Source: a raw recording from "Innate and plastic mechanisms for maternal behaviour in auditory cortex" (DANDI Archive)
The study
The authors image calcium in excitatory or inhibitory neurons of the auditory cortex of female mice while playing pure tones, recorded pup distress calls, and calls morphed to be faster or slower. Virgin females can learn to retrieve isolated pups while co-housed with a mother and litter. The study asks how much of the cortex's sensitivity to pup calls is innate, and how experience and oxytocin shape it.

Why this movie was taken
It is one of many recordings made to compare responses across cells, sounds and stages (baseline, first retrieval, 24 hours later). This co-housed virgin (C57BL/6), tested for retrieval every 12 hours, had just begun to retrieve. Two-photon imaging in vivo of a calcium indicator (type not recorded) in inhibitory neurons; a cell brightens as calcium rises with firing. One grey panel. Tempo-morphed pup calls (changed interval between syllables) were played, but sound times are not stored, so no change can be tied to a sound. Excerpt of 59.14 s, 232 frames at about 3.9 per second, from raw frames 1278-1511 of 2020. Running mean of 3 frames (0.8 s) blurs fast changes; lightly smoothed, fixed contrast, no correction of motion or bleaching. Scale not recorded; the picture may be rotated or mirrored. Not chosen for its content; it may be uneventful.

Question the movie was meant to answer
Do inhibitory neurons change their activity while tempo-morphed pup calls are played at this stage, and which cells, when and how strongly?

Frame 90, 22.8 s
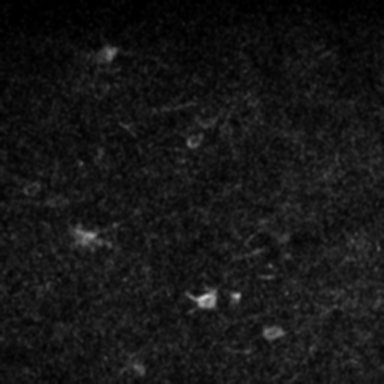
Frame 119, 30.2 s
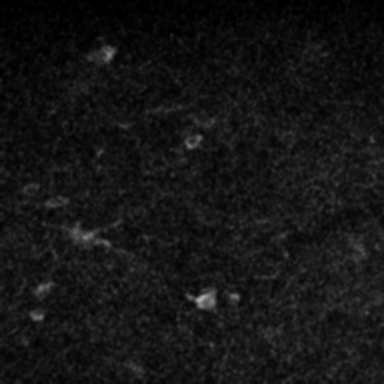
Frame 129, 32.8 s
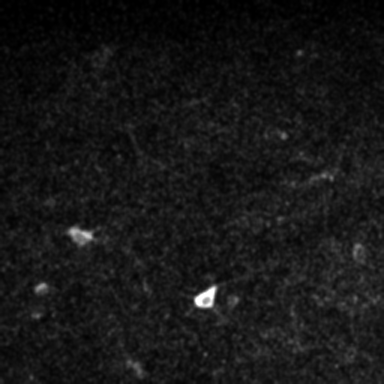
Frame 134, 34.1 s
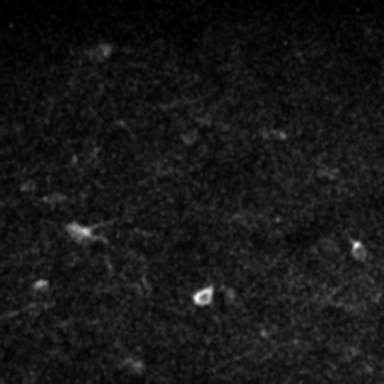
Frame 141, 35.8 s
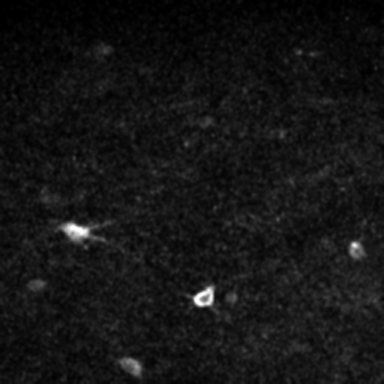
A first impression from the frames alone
Two separated interneurons rise and fall together while the immediate neighbour follows a different course. Seen: the larger lower cell and the star-shaped cell share maxima near 24-25, 27-28, 36-38 and 42.5-43 s and dip together near 39.4 and 46.6 s. The small round cell stays low at 25.6-26.6 s and stays bright at 45.6-47.1 s while its larger neighbour falls. Earlier notes put the pairing at a correlation of about 0.8 here and in a steadier recording of the same field. The match has exceptions: at 32.8-33.8 s the larger cell is far brighter relative to its own range, and near 57 s the star-shaped cell climbs without a matching climb in the larger one. Known: interneurons of one class often share inputs and can be electrically coupled. Inference: functional grouping that ignores distance, from shared class, shared input or arousal. Depth movement is less likely to couple two distant cells while sparing the adjacent one, but a tilted plane and the cells' different depths keep it possible.

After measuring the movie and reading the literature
Two distant inhibitory neurons brighten together across sessions
In one mouse's hearing cortex, two inhibitory neurons well apart from each other brightened and dimmed together in 3 of 3 one-minute clips, one of them from before she met pups, but the cell beside one of them often followed too.

Two inhibitory neurons about 140 displayed pixels apart in the auditory cortex of mouse NV28 brighten and dim together in 3 of 3 clips: 0.79 in the main movie, 0.87 in a second first-retrieval recording and 0.91 in a baseline recording from before co-housing. The second half of the finding, that the adjacent round cell goes its own way, is much weaker. It is clear in 1 of 3 clips. In the main movie the round cell follows the star-shaped cell at 0.62, not distinguishably less than the larger cell does. At baseline a dim spot in its place follows the pair at about 0.74.

The pairing is unlikely to be chance: none of 2000 phase-randomised surrogates matched it in any clip. Image matching places the same two cells in all three (0.97-0.99). Running means and clipping could inflate or distort the value, but in 5-frame steps it is 0.78 in all three, and 0.69 in the 57 nearly unclipped frames of main. Each clip holds only a minute and few slow events.

Focus is the serious rival. The plane visibly shifts between 22 and 38 s, and a soma focus index registers it. In frames matched on lateral position and on a focus index for each cell, the pair stays at 0.85, 0.80 and 0.84. Harsher controls cut it: own-shape components with shift leave 0.58, 0.58 and 0.60, and six background components leave 0.52, 0.53 and 0.57. Those regressors may also remove real activity. Focus probably adds to the correlation and probably does not make all of it; true depth cannot be recovered from one plane.

What is seen is co-variation, loosely shared with a bottom and a left cell. Its cause is untested. Image motion relates to the pair positively in one clip, negatively in one and hardly in the third. Sound times, pupil, running and cell class are missing, and electrical coupling cannot be judged at 0.26 s sampling. The pair was already correlated in the baseline clip, so first retrieval is not needed for it.

The nearest paper opened, PMC6557841, already shows strong within-class synchrony of inhibitory cells across 200 um in visual cortex, beside uncoupled ones; PMC9279161 links such correlations to subtype and state. Distant pairs at 0.76-0.79 also appear in each of the three movies of two other mice. What is left as new is small: one pair, in one mouse, correlated at both stages. The source paper could not be opened.

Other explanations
1. Depth or tissue movement as the main cause (about 12%), as a contributor (about 50%). For: visible focus change at 22-38 s in main; the drops to 0.51-0.60 above. Against: focus-matched frames stay at 0.80-0.85; steady stretches stay at 0.77 (main) and 0.89-0.94 (rec_15980813). True depth cannot be measured from one plane.
2. Arousal or movement drive (about 50% as a contributor; not exclusive). For: r with motion speed 0.45 and 0.55 in rec_15980827. Against: -0.32 and -0.41 in main, 0.05 and -0.10 in rec_15980813; removing the mean of the other cells leaves 0.75, 0.87, 0.67. No pupil or running data.
3. Common response to sounds (about 35% as a contributor): untestable, sound times not stored.
4. Chance or choosing bright cells (below 5%): surrogates above; the two strongest cells correlate at -0.65 and -0.33 in 2 of 3 movies of other mice, but 0.81 in the third.
5. Optical cross-talk or common gain (below 3%): about 140 displayed px apart; regressing neuropil leaves 0.82, 0.86, 0.91.

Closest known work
PMC6557841 (passages opened) is nearest: mouse visual cortex, labelled classes; PV cells synchronised with almost every other PV cell in the field (mean 0.56), strong within 200 um; VIP cells 0.28; SST cells split into uncoupled and strongly coupled groups; locomotion changes the values. Same: some inhibitory cells co-vary at a distance, others do not. Differs: visual cortex, class known, many pairs. PMC9279161 (passages opened): V1, asks whether correlations are stronger within than across inhibitory subclasses, types and subtypes; correlations follow a transcriptomic axis that also predicts state modulation. PMC8376248 (not opened, abstract only): pyramidal ensembles lasting weeks. Left as new: only that one unlabelled pair in auditory cortex is strongly correlated in a baseline clip and in two first-retrieval clips of one mouse.

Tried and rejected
Processing: the running mean (3 or 5 frames) and smoothing inflate correlations and blur lags. With smoothing made about equal, big-star is 0.79, 0.88, 0.91; in steps of 5 frames 0.78 in all 3. Fixed contrast clips big, which flattens peaks. The excerpts are about a minute each, few slow events, so r is uncertain; main also starts the measured range at the reader's frame 80. Projection was not used. No duplicated frames in main.
Rejected as first stated: the neighbour as independent. Distance as predictor of correlation: r -0.24 to +0.06 across 6 movies. Nine of ten literature searches used.

